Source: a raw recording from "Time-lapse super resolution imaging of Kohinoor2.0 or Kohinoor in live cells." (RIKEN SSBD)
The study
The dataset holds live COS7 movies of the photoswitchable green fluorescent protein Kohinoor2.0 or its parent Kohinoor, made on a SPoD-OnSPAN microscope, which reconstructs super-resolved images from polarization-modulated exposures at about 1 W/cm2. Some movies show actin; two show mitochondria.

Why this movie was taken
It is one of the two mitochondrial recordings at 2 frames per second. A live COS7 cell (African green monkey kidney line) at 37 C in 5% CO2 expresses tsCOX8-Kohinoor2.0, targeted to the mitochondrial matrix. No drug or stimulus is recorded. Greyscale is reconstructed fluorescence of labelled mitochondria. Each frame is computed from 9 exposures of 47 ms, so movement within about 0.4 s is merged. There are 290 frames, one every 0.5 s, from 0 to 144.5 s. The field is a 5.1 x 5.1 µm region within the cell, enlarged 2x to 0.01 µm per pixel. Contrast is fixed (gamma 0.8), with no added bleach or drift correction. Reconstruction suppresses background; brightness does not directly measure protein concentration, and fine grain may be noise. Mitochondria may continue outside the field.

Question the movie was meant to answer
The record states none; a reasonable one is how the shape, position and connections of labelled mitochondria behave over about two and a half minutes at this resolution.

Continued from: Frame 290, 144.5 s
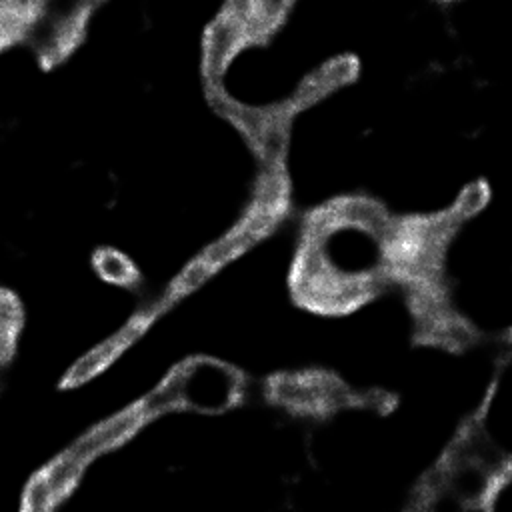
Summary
The COS7 cell keeps its mitochondria under continual pull and recoil, probably from microtubule motors acting against elastic membranes, while matrix shifts between swollen and narrow parts. Known fusion (mitofusins, OPA1) and fission (Drp1, ER) machinery is unlabelled here. The long tubule starts unbranched, kinks toward the ring mitochondrion by 25 s and gains a lasting branch. That branch contacts the ring mitochondrion (25 to 45 s, again near 51 s) and then an upper neighbour, appearing continuous with it at 92.5 s but parting by 96 s. It stretches to about 1.2 µm by 101 s, recoils by 114 s, becomes a bulb on a thread at 129.5 s and refills by 138 s. The ring mitochondrion closes its ring by about 36 s, and pulls out a thin tubule from 53.5 s that it reabsorbs by 106 s. Farther down, the long tubule and a parallel neighbour bridge from about 15 s and enclose a second space by 23 s. The neighbour's hooked process opens and closes around it repeatedly. After the bridge parts near 95 to 98 s, the hook closes on its own parent from 103.5 to about 121 s and again from 136 s. Most necks narrow and recover.

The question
The movie answers this partly. Shape and position are clear: mitochondria slide, bend, branch, retract and form rings within seconds, as comparing 0, 38, 71, 106 and 144.5 s shows. Constriction alone did not lead to division: the ring mitochondrion's process refilled after 7.5 to 10 s, and the long tubule's necks recovered after 50.5, 89 and 138 s. Connections are less certain. Signal bridges often lasted only seconds, as at 36 to 40.5 s, 90 to 95 s and 136 s, favouring contact, overlap or brief fusion. Others lasted longer: the lower bridge held from about 15 to 60 s, went, returned by 67 s and parted at 95 to 98 s. The upper neighbour's apparent cut at 80.5 s showed almost no link for 16 s before reconnecting. Dim signal also spans most gaps under about 0.2 µm, so faint bridges there carry little weight. Without membrane labels, depth or a matrix-mixing test, no fusion or fission is established.

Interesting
First, two unlabelled spaces become ringed. The first hole fills and clears repeatedly, without lasting rim breakage after 38 s. The second is at first shared by two mitochondria, and its rim opens at different places in turn: the hook's tip, the lower bridge near 63 s, and the hook's base at 78.5 to 82 s. Later the hook's rim is open from about 122 to 135.5 s. Rings could enclose ER or cytosol. In uncoupled HeLa cells and mouse fibroblasts, apparent mitochondrial rings were indented spheroids rather than true rings in three dimensions (PMC5762872), so depth matters; light stress is also possible. The rings' presence in projection is fairly sure, self-fusion unsure. ER co-labelling, volumetric imaging and lower light doses would test this.

Second, from about 60 s to the end the ring mitochondrion's corner usually stays within 0.25 µm of the long tubule although both move and reshape. The dim signal between them is no brighter than between other neighbours equally close, so blur explains it; a matrix connection is not supported. The lasting closeness could reflect an outer-membrane or ER tether, or simple crowding; confidence is low. Outer-membrane and ER labels, or correlative electron microscopy, could tell.

Third, the thin tubule (53.5 to 92.5 s) advances near 0.3 µm/s, recoils and advances again. This resembles dynamic tubulation in COS-7 cells, where KIF5B pulls out and retracts thin tubules, mostly at ER contacts (PMC7478960); free-ended nanotunnels are also described in human muscle (PMC6513570). Extension and reabsorption are fairly sure, motors a guess. The dataset's other mitochondrial recording also shows a thin tubule drawn from a mitochondrial body. Test with microtubule labels, kinesin inhibition and matrix photoactivation.

